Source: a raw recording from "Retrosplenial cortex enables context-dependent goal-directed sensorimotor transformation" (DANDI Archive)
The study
Thirsty head-fixed mice lick for water after a brief single-whisker deflection, rewarded in only one of two background noises; licking after a tone is always rewarded. The authors image dorsal cortex and, in some sessions, aim a blue laser at one site per trial to ask how context affects cortical activity between sensation and movement.

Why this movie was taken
One of many session recordings, not chosen for its content. Awake mouse PB185, left cortex through the skull, widefield jRGECO1a (brighter: more population calcium; blood volume also contributes). VGAT-ChR2, inferred: laser excites inhibitory neurons. One dF/F panel, each pixel's 25th percentile subtracted, -3.8% (black) to +12.8% (white); no haemodynamic, motion or bleaching correction. Anterior right, lateral up, midline at bottom; top right is outside the brain. Pixels 27.8 µm; 0.1 s per frame (5 averaged). Four 5 s trials joined, so the picture jumps every 5 s. Pink noise (whisker unrewarded). Laser 1 s from each onset (x, y from top left): 1 s no stimulus, (94%, 46%), no lick; 6 s whisker, control site off left edge, lick ~6.5 s; 11 s tone, (38%, 17%), lick ~11.6 s, water; 16 s whisker, (49%, 46%), lick ~16.9 s. A bright spot under the laser would be artefact.

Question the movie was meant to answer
Does cortical signal change around stimulus, laser and licking, where and when, and does it differ between trials?

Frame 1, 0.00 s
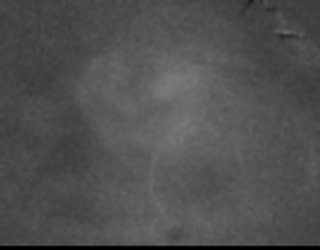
The dorsal cortex of this awake mouse is in a quiet but not silent state one second before any trial event. Excitatory and inhibitory neurons here form linked sensory, motor and frontal areas. A whisker deflection normally reaches barrel cortex via brainstem and thalamus within tens of milliseconds, then spreads to secondary somatosensory and whisker motor cortex. Licking engages anterolateral and more widespread motor and orofacial areas. jRGECO1a reports the summed calcium of these populations, neuropil included, and its decay over hundreds of milliseconds smears rapid spiking.

The experiment asks how context gates this route: under pink noise the whisker earns nothing, whereas a tone still does. Laser-driven VGAT interneurons should release GABA and silence nearby pyramidal cells, testing which node matters.

Now most of the cortex sits only slightly above its own low level, with weak, diffuse patches in central and mid-lateral cortex, probably sensorimotor territory, and a dimmer posterior region. This patchiness fits spontaneous activity, perhaps from small movements or arousal, though one frame cannot exclude slow blood-volume differences. The thin line running toward the midline is probably a surface vessel, a reminder that haemodynamics are uncorrected. No area stands out as strongly activated.

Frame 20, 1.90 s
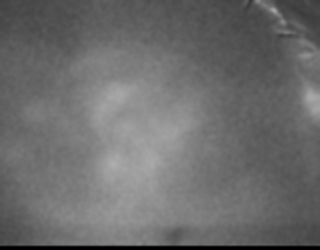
Sensorimotor cortex becomes broadly active late in this interval, although the animal received no stimulus and did not lick. Until about 1.6 s, small patches in mid-lateral and posterior cortex brighten and fade at shifting sites, as expected of spontaneous population activity. By 1.9 s a large central territory, extending toward the midline and posteriorly, has risen together, with two stronger foci. Probably this is a self-initiated body or whisker movement, or an arousal change, recruiting limb, trunk and motor areas. The skull-edge contrast sharpens at the same moment, hinting at movement, so some of the increase could be a motion artefact. A rise within about 0.3 s is fast for blood volume.

The compact anterior spot appears with the laser and lies close to its target. Blue light makes jRGECO1a brighten without calcium (PMC4846379), so it is probably artefact rather than excited cortex. Tongue/jaw and anterolateral motor cortex, steady beforehand, falls by about 1-1.5% within 0.1-0.2 s of laser onset while posterior cortex rises. This fits VGAT-driven inhibition, which spreads about a millimetre (PMC6892606); the same target gave one clear and one weak drop in another mouse. The drop fades from 1.4 s with the laser still on, and one trial cannot exclude chance. The laser clearly does not prevent the distant activation.

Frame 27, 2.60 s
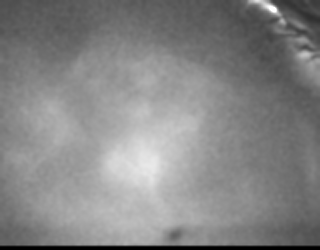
The spontaneous activation grows into a sustained sensorimotor response, still without stimulus or lick. By 2.1-2.2 s the separate foci have merged into an oblique band running from a medial focus toward anterolateral cortex, probably hindlimb and forelimb areas. A more lateral patch, perhaps whisker or face cortex, peaks briefly near 2.2 s. The band's anterolateral arm then weakens while the medial focus stays active and is strongest at 2.6 s, and posterior cortex brightens too. This changing balance suggests continuing limb or trunk movement, with motor drive and sensory feedback recruiting different body areas, rather than one event decaying through the indicator.

The anterior spot disappears by 2.1 s, as the laser ends, supporting light artefact. Nearby cortex shows no abrupt rebound, and the central activity began earlier, so release from inhibition did not start it. By 2.6 s the signal has also risen widely; renewed sharpening at the skull edge suggests movement, and delayed blood-volume changes could now contribute.

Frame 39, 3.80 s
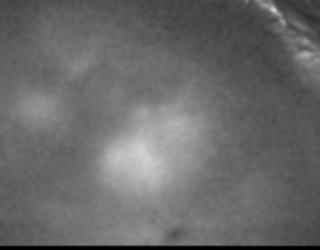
Limb and trunk sensorimotor cortex reaches its strongest activation so far, still without stimulus or lick, then quickly quietens. From 2.6 to 3.0 s the medial, probably hindlimb, focus climbs to the display limit and the anterolateral, probably forelimb, arm is recruited again. A small lateral focus flares near 3.2 s. The medial focus remains high through 3.6 s while the arm and surrounding cortex weaken. Such persistence more than a second after laser offset suggests ongoing movement with renewed motor drive and sensory feedback, rather than indicator decay from one burst or rebound from inhibition.

Posterior cortex is regulated separately: its broad activity fades while the medial focus peaks, then a compact patch, perhaps visual cortex, emerges at 3.6-3.8 s as sensorimotor activity falls. The steep drop by 3.8 s probably means firing had subsided and calcium was being cleared. However, cortex dims widely too and the skull edge changes, so a shared arousal change or motion may contribute.

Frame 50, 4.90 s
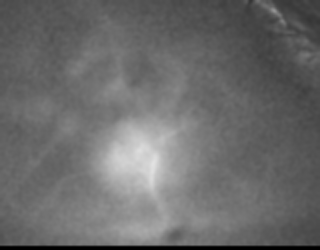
Hindlimb/trunk cortex, the probable identity of the medial focus, stays active to the end of this no-stimulus trial. The focus fades only gradually until about 4.5 s, then rises again by 4.7-4.9 s, so the earlier suggestion that firing had largely subsided by 3.8 s was premature. Persistence nearly 3 s after laser offset favours continuing movement or posture-related feedback over indicator decay. The probable forelimb arm weakens, recovering only partly and briefly near 4.7 s, while the posterior, perhaps visual, patch fades. Weak lateral patches come and go without a sustained whisker or face response.

A vessel across the medial focus changes from dark at 4.0-4.2 s to bright from 4.5 s, and finer vessels emerge by 4.9 s. This reversal is probably too fast for vessel dilation alone and suggests slight brain displacement. Blood-volume change may add to it, so part of the late rise may not be neuronal.

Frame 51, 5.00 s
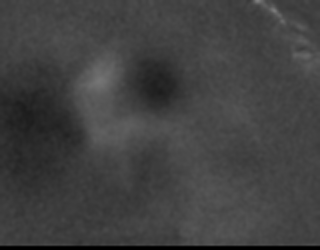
This is a new trial in the same mouse, so the disappearance of the medial, probably hindlimb/trunk, activity is the join between recordings and not a 0.1 s shutdown. Cortex is now in a quieter, differently distributed state, one second before the whisker deflection and laser. Most areas sit near their own low level. A modest patch of activity occupies mid-lateral cortex, possibly whisker or face territory, and continues weakly toward central sensorimotor cortex; with no stimulus yet, this is probably spontaneous activity or slight whisker or facial movement.

A compact area just anterior to that patch and a broad posterior region lie below their usual low level. Their populations are probably firing less, although lower blood volume or slow drift could contribute. The laser is not yet on, so this dimming is not evidence of evoked VGAT inhibition. Any whisker response must be judged against this uneven starting state, particularly the lateral patch that is already active.

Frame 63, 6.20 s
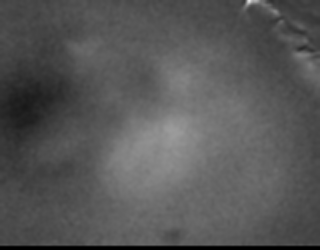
Sensorimotor cortex is now broadly recruited, starting about 0.1 s after the whisker deflection and some 0.4 s before the lick. Until then activity only flickered: the lateral patch flared near 5.4 s, posterior cortex rose weakly at 5.6 s, the map was almost even by 5.8 s, and a mid-lateral patch flashed at 5.9 s while barrel cortex dipped. The anterior dim area largely refilled by 5.4 s, so slow drift or low blood volume, which I offered earlier, explains it poorly; a brief drop in firing is likelier.

In the stimulus frame a compact lateral spot appears and persists weakly. It lies at registered auditory cortex, not barrel cortex, so stimulator sound or movement could drive it. Barrel cortex rises too, but less than its neighbours, so no separate whisker response stands out; in other mice that response is focal in primary and secondary whisker somatosensory cortex (PMC8285666). By 6.2 s the larger rise fills central, probably limb, cortex, with a smaller focus anterolaterally. This probably reflects sensory spread mixed with movement and lick preparation. Posterior cortex nearest the off-field laser stays darkest, arguing against scattered light, but the sharpened skull edge suggests movement contributes.

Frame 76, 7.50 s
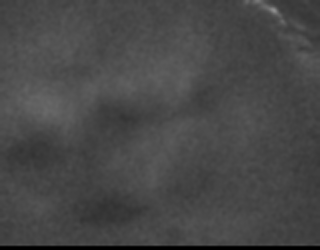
Sensorimotor cortex rises to a peak around the unrewarded lick, then quietens within about a second. The probable limb territory is already near maximal at 6.4 s, just before the lick, so sensory feedback from the tongue cannot have started the rise; movement preparation or accompanying body movement probably did. Tongue/jaw sensory cortex, part of the anterolateral arm, peaks at 6.6 s, just after the lick, when such feedback could add to it. The medial, probably hindlimb/trunk, focus outlasts the arm at 6.8 s. Barrel cortex rises only with the general activation and is already falling by 6.5 s, so no sustained local whisker response stands out.

Activity falls steeply between 6.8 and 7.3 s, consistent with reduced firing and calcium clearance. No water follows, so the animal probably makes no long drinking bout. Laser offset falls within this decline, but its off-field site makes it an unlikely cause. Posterior cortex, intermittently dim during the peak, brightens modestly by 7.5 s, resembling the exchange in the first trial. The skull edge settles in parallel, so motion may inflate both rise and fall.

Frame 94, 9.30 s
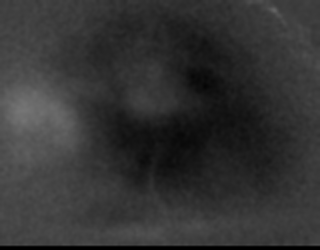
Tongue/jaw and neighbouring sensorimotor cortex drops below its own usual low level after the lick, while posterior, perhaps visual, cortex grows more active. A compact mid-lateral patch, possibly whisker or face cortex, first flares at 7.8 s, with the laser off and no new stimulus, and is largely gone by 8.1 s. A low-activity zone then opens just anterior to it, centred on registered tongue/jaw somatosensory cortex. It is well developed by 8.2 s, eases at 8.7-8.9 s, then deepens and spreads, reaching tongue/jaw motor and central, probably limb, cortex by 9.3 s. It surrounds a less suppressed mid-lateral island, and small patches reappear there along the way.

Probably the animal has stopped licking and is settling into quiet wakefulness, with less motor drive and synchronised pauses in firing. The skull edge has faded, compatible with stillness. Increased blood volume, absorbing light seconds after the lick-related activity, may deepen the dimming, but the sharp spread between 9.0 and 9.3 s, the earlier easing and the brief patches favour neural change. The off-field laser ended about a second before the dark zone appeared, making direct VGAT inhibition unlikely.

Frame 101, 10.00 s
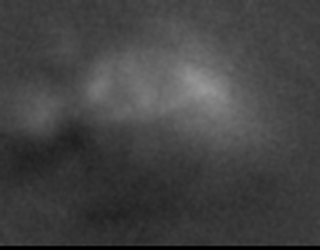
Sensorimotor cortex recovers from its low state piecemeal before the whisker trial ends. The mid-lateral island spreads anteriorly at 9.4 s, and by 9.5 s tongue/jaw and frontal motor cortex have refilled, while central, probably limb, cortex is still low. The remaining pause then shifts: it deepens again centrally at 9.6 s, by 9.8 s it occupies the mid-lateral territory, barrel cortex included, that had been relatively active, and it is shrinking at 9.9 s. Such relocation within 0.1-0.2 s strengthens the case for local pauses in population firing over slow blood-volume change, as known in quiet wakefulness. Posterior, perhaps visual, cortex stays active throughout, so its activity is not tied to one configuration of the pause.

At 10.0 s a new trial begins, so the abrupt lateral activation is a join. One second before the tone, probable whisker, face and tongue/jaw cortex is already active, strongest anteriorly, while medial and posteromedial cortex is low. This is probably spontaneous facial movement. The coming laser site lies near this band's lateral edge, so silencing or tone responses must be judged against that raised baseline.

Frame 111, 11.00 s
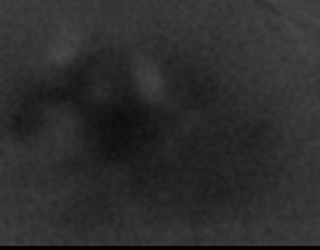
Spontaneous activity flickers through lateral sensorimotor cortex and gives way to a widespread pause just as the tone and laser arrive. Probable whisker and face cortex peaks near 10.2 s, weakens sharply by 10.3 s, then flares again at 10.5-10.6 s in a smaller, more posterior patch at registered barrel cortex, with posterior, perhaps visual, cortex joining at 10.5 s. Between bursts, at 10.1 and 10.4 s, posterior cortex dips deeply. By 10.7 s only a weak arc remains, and at 10.8 s most areas are below their usual low level. Posterior cortex falls too, so it does not always trade off with sensorimotor cortex.

These short, relocating bursts resemble the local, large fluctuations known in quiet wakefulness (PMC6331430), making the sustained facial movement I suggested less likely. Some drops are faster than jRGECO1a's half-decay of about 0.4 s (PMC4846379), yet the skull edge stays still, so brain displacement explains them poorly.

At 11.0 s, the first frame of tone and laser, the pause deepens centrally, with faint islands laterally. Its milder phase at 10.8-10.9 s came before the laser, so that part is not VGAT inhibition; the deepening could be. No spot marks the target yet. I expected a raised baseline at the tone; it is low.

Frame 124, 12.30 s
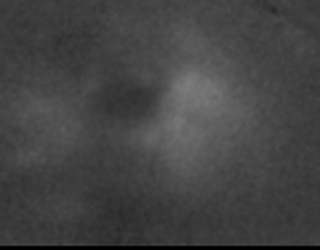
After the tone and laser the sensorimotor pause deepens, broken once by a brief burst, and the lick falls near its lowest point. Central and tongue/jaw cortex drops sharply at 11.1 s, mid-lateral, perhaps whisker or face, cortex flares at 11.2 s, and both are far below baseline by 11.3 s. By 11.5-11.6 s a large central territory has fallen below the display floor, unlike the whisker trial, where the lick accompanied peak activity. Licking here apparently needed no broad cortical rise; subcortical circuits could probably drive it.

The lateral spot, clear from 11.2 s, lies near the laser target and fits light artefact. The pause began mildly before the laser and reaches far from the target, so a spontaneous or tone-related pause remains plausible. Recovery, however, is graded. Hindlimb and posteromedial cortex lifts by 11.8 s, during the laser, whereas lateral cortex around the target stays deeply low until 12.0 s and refills at 12.1 s, just after offset. This fits VGAT inhibition and lost recurrent excitation holding nearby cortex down; inactivation is known to spread beyond the light (PMC6892606).

By 12.3 s tongue/jaw and anterior-central cortex is active, probably with drinking movements or rebound, while an adjacent mid-lateral patch remains low. The skull edge barely changes, so displacement explains little of this.

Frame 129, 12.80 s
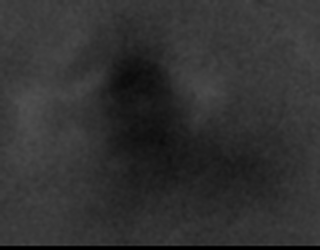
Sensorimotor cortex falls into a second deep pause, about 0.8 s after the laser ended, so this one needs no direct VGAT inhibition. The recovery is brief: the small low patch in mid-lateral, perhaps whisker or face, cortex partly refills by 12.5 s while anterior-central activity narrows to lateral foci. Central cortex fades by 12.6 s as posterior, perhaps visual, cortex brightens. At 12.7 s separate mid-lateral and central low zones appear, and by 12.8 s they have deepened and merged toward anteromedial cortex, while posterior activity wanes.

A pause returning without light makes an intrinsic cause more plausible for the start of the tone-trial pause too, perhaps alternating active and silent network states. The short activation also weakens my suggestion that drinking movements drove it, since drinking would probably last longer. The final drop is fast for jRGECO1a decay, but the skull edge stays still throughout, so motion explains it poorly.

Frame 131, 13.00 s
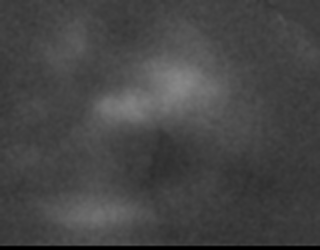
Sensorimotor cortex comes out of its second pause in a fast, staggered burst. At 12.9 s the mid-lateral, perhaps whisker or face, cortex is already refilling while the pause deepens centrally, so the silent zone shifts medially rather than ending everywhere at once. A small anterolateral focus, faint at 12.8 s, strengthens first. By 13.0 s it has expanded and a second focus appears just behind it, in barrel cortex, which was low moments before. A separate strip near the posterior midline, probably retrosplenial cortex, also turns on, and central cortex is refilled but still the lowest region.

Growth from a surviving active patch, with a distant partner joining within 0.1 s, suggests recurrent and long-range excitation restarting the network, perhaps helped by thalamic input. This fits the alternating active and silent states proposed earlier. The laser ended a second ago, so direct rebound from VGAT inhibition is unlikely. Licking or facial movement could still influence firing, but the skull edge stays still, so displacement is an unlikely source.

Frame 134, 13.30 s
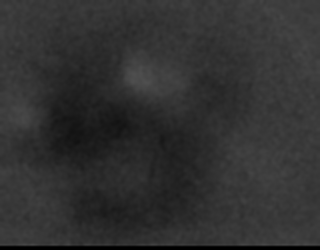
The restarted network does not hold its active state: within 0.3 s sensorimotor cortex falls into a third deep pause. Both lateral foci and the probable retrosplenial strip fade together by 13.1 s. The map is nearly even at 13.2 s, and by 13.3 s much of posterolateral and central cortex is well below its usual low level. Retrosplenial cortex, which joined the burst, now joins the pause too, suggesting that shared long-range or thalamic drive recruits and releases these areas together. An active mid-lateral island, perhaps whisker or face cortex, stands out again, so the silence is still not global.

Repeated pauses at uneven intervals support switching between active and silent states, as known in quiet wakefulness. Synaptic depression or potassium-driven hyperpolarisation may end each burst. The laser is long off, excluding direct VGAT inhibition. The last drop is fast for jRGECO1a clearance, but the skull edge does not change with it, so displacement is unlikely to exaggerate it; drinking could still shape the firing.

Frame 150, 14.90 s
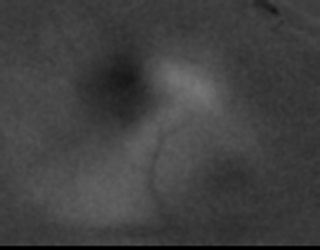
The third pause does not simply persist: cortex flips rapidly between silent and active states before quietening lifts. Posterior, probably visual, cortex is silent at 13.5, 13.8, 14.0-14.1, 14.3-14.4 and 14.6 s but active again at 13.9 and 14.2 s, an apparent cycle near 0.3 s that could hide a faster rhythm at ten frames a second. The mid-lateral island, perhaps whisker or face cortex, flashes at 13.6 s and reappears weakly until 14.2 s. At 14.3 s the pause becomes nearly global, retrosplenial cortex included. By 14.4 s the island is silent while anterolateral, probably tongue/jaw, cortex activates along the pause's edge. The low zone splits by 14.6 s. By 14.7-14.9 s posterior and posteromedial cortex is active, with a focus at tongue/jaw sensory cortex; a whisker somatosensory patch stays low, overlapping only part of the former island.

Switching within 0.1 s is too fast for blood volume, and the skull edge stays still until 14.9 s, so local changes in firing are the likelier cause. Local, large, slow fluctuations are known in quiet wakefulness (PMC6331430). The edge sharpens slightly at 14.9 s, suggesting movement or arousal as activity returns. Posterior cortex is clearly not spared from these pauses.

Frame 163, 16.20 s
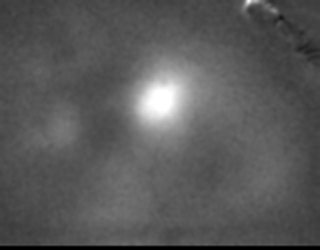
A new trial starts at 15.0 s, so the change from the tone trial's pattern is a join. Before the whisker deflection, cortex is again switching between states: a mid-lateral patch, perhaps whisker or face cortex, is active at 15.1-15.3 s while tongue/jaw and posteromedial, probably retrosplenial, cortex is low. At 15.4 s activity returns widely within 0.1 s, strongest in anterolateral cortex around the tongue/jaw sensory area. That focus peaks at 15.7 s and weakens but persists, so the stimulus meets an already active network.

From 16.1 s frontal, whisker motor, retrosplenial and probable hindlimb cortex rises together, by 2-3% at 16.2 s and about 0.7 s before the lick, much as in the control-site whisker trial. The rise is larger far from the laser than near it, so scattered light explains it poorly. It is probably sensory spread or a movement evoked by the deflection, since the skull edge sharpens in the same frame.

An intense compact spot forms posteromedial to the focus by 16.1 s, near the laser target, and is probably light artefact; its glare hides the target's own response. The focus's anterior flank does not fall further with the laser. A posterior patch persists from an earlier band, and no separate whisker response is clear.

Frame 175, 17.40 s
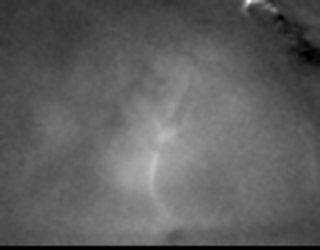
Frontal and medial cortex, recruited just after the whisker deflection, stays active up to the unrewarded lick, while lateral cortex behind the laser target falls silent. Anterolateral and whisker motor cortex holds at roughly 2-3% from 16.2 s, with only a shallow dip at 16.5 s, so here too the broad rise precedes the lick. A pause opens just posterior to the target by 16.4 s, next to and partly including barrel and secondary whisker cortex. It absorbs the posterior patch and by 17.0 s reaches farther back, yet the animal licks at about 16.9 s.

The target spot is fading at 17.1 s and gone by 17.2 s, confirming light artefact, and the pause lifts in the same frames. That timing fits VGAT inhibition withdrawing local excitation and then releasing it; flanking pauses also lifted at laser offset in another mouse. Similar pauses here lifted as fast without light, so the cause is not settled. The target shows no strong local rebound.

After the lick lateral cortex refills, so activation becomes broadest. Probable hindlimb/trunk cortex, climbing from 16.6 s, is strongest at 17.2-17.4 s, suggesting body movement with the lick. The vessel crossing it brightens gradually, as in the first trial, so displacement or blood volume probably contributes.

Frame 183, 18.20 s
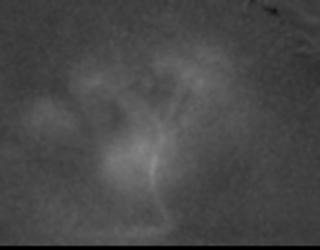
The broad activation after the unrewarded lick breaks up into separate sensorimotor nodes. Anteromedial and surrounding cortex dims steadily over about 0.7 s, which fits reduced firing plus gradual jRGECO1a clearance. The probable hindlimb/trunk area outlasts it, still strongest at 18.2 s though declining, as in the first two trials. Continuing body or postural movement probably keeps it driven.

Other areas become more distinct as the background falls. Mid-lateral, perhaps whisker or face, cortex forms a focus by 18.2 s, as does anterolateral, perhaps forelimb or orofacial, cortex. The posterior, perhaps visual, patch fades by 17.7-17.8 s and returns by 18.1-18.2 s, so it is re-excited rather than merely unmasked.

Cortex at the laser target declines with its neighbours and shows no late rebound a second after offset. The skull edge and the medial vessel fade together, so settling motion, and perhaps blood volume, probably contributes to the general dimming, but cannot easily explain the separate foci.

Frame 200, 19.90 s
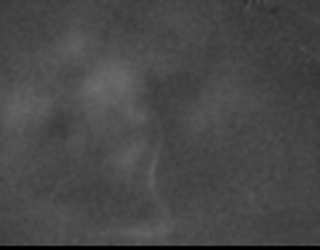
Cortex slips from the post-lick activation back into alternating local activity and pauses, while limb areas are still intermittently recruited. The probable hindlimb/trunk focus fades by 19.0 s, returns at 19.3 s and shrinks to small foci by 19.6 s. This looks like a fresh burst, perhaps a small postural movement, rather than indicator decay. The vessel beside it stays faintly bright throughout, so displacement or blood volume explains the focus's return poorly.

Posterior, perhaps visual, cortex goes silent at 18.8-19.0 s, reactivates as a compact patch at 19.3 s, then pauses deeply over a wider area by 19.6 s, when a small far-lateral focus ignites. The pause largely refills by 19.9 s, as mid-lateral, perhaps whisker or face, cortex becomes active. Such fast relocation again favours local network switching.

Anterolateral cortex fades by 19.3 s, and a low patch opens near the former laser target. More than 2 s after offset, this is unlikely to be direct VGAT inhibition, so similar dimming during laser trials cannot by itself be credited to the light.

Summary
Sensory, motor and frontal areas of this awake mouse's cortex excite one another. Probably shaped by movement and arousal, the network alternated between broad sensorimotor activation and patchy, relocating pauses. jRGECO1a reports this as summed population calcium, mixed with uncorrected blood and motion signals.

Without stimulus or lick, sensorimotor cortex activated by 1.9 s; its probable hindlimb/trunk focus reached the display limit at 2.7-3.6 s, was broadest near 2.9 s and persisted to 4.9 s. In the control-site whisker trial, activity rose from 6.1 s, peaked around the lick (6.3-6.6 s), then tongue/jaw and central cortex fell below its usual low level by 9.3 s. In the tone trial, a mild pause preceded tone and laser (10.8-10.9 s). After a brief burst at 11.2 s, a deeper pause met the lick at 11.6 s. Further pauses followed at 12.8 and 13.3 s, then posterior cortex switched on and off until a near-global pause at 14.3 s. In the last whisker trial, frontal and medial cortex rose at 16.1-16.2 s and stayed active to the lick, while a pause grew behind the laser target (16.4-17.0 s). Activation was broadest at 17.2-17.4 s, split into foci by 18.2 s, and switching resumed.

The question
Partly. Cortical signal clearly changes around the events and differs between trials. In both whisker trials frontal, medial and probable limb cortex rises within 0.1-0.2 s of the deflection (6.1-6.2, 16.1-16.2 s), well before the lick, together with skull-edge movement; after the tone the same areas fall (11.0-11.1 s). Sensorimotor cortex peaks at the first lick, is deeply low at the tone-trial lick (11.6 s), and is frontally active but laterally low at the last (16.9 s). Causes remain unresolved: a comparable activation occurs with neither stimulus nor lick (1.9-4.9 s), pauses recur without light (12.8-14.6 s, 19.6 s), and starting states differ (5.0, 11.0 s). No separate, sustained whisker response stands out; the compact spot at 6.0-6.2 s lies at auditory cortex. Target spots at 1.9, 11.2 and 16.2 s are probably artefact. Local VGAT inhibition is suggested, not proven: anterior cortex drops at laser onset (1.0-1.2 s), and cortex beside the target refills at laser offset (12.1, 17.1 s). Single trials of each type, all under pink noise, cannot test context.

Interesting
1. Probable hindlimb/trunk cortex outlasts neighbouring areas (3.0-4.9, 6.8, 17.4-18.2 s). Postural movement may keep driving it. The persistence is fairly certain; its identity and cause are not, since a nearby vessel also changes. Test with limb video, somatotopic mapping and haemodynamic correction.

2. Pauses relocate within 0.1-0.3 s, and posterior cortex flips on and off about every 0.3 s (13.5-14.6 s) while the skull edge is stillest. A tdTomato control from another mouse shows no such patches, arguing against blood or motion. This could mean local active and silent states, as known in quiet wakefulness (PMC6331430), or a faster rhythm undersampled at ten frames a second. Confidence is moderate for the pauses, low for their mechanism. Test with multisite electrode recordings, pupil tracking and faster imaging.

3. The mouse licks at about 11.6 s with central cortex in a deep pause, and at 16.9 s with lateral cortex low. Broad activation may be unnecessary for licking, which subcortical circuits could drive. Confidence is low: three licks, two with the laser on cortex in view. Test with many laser-off trials grouped by pre-stimulus state, plus brainstem recordings.

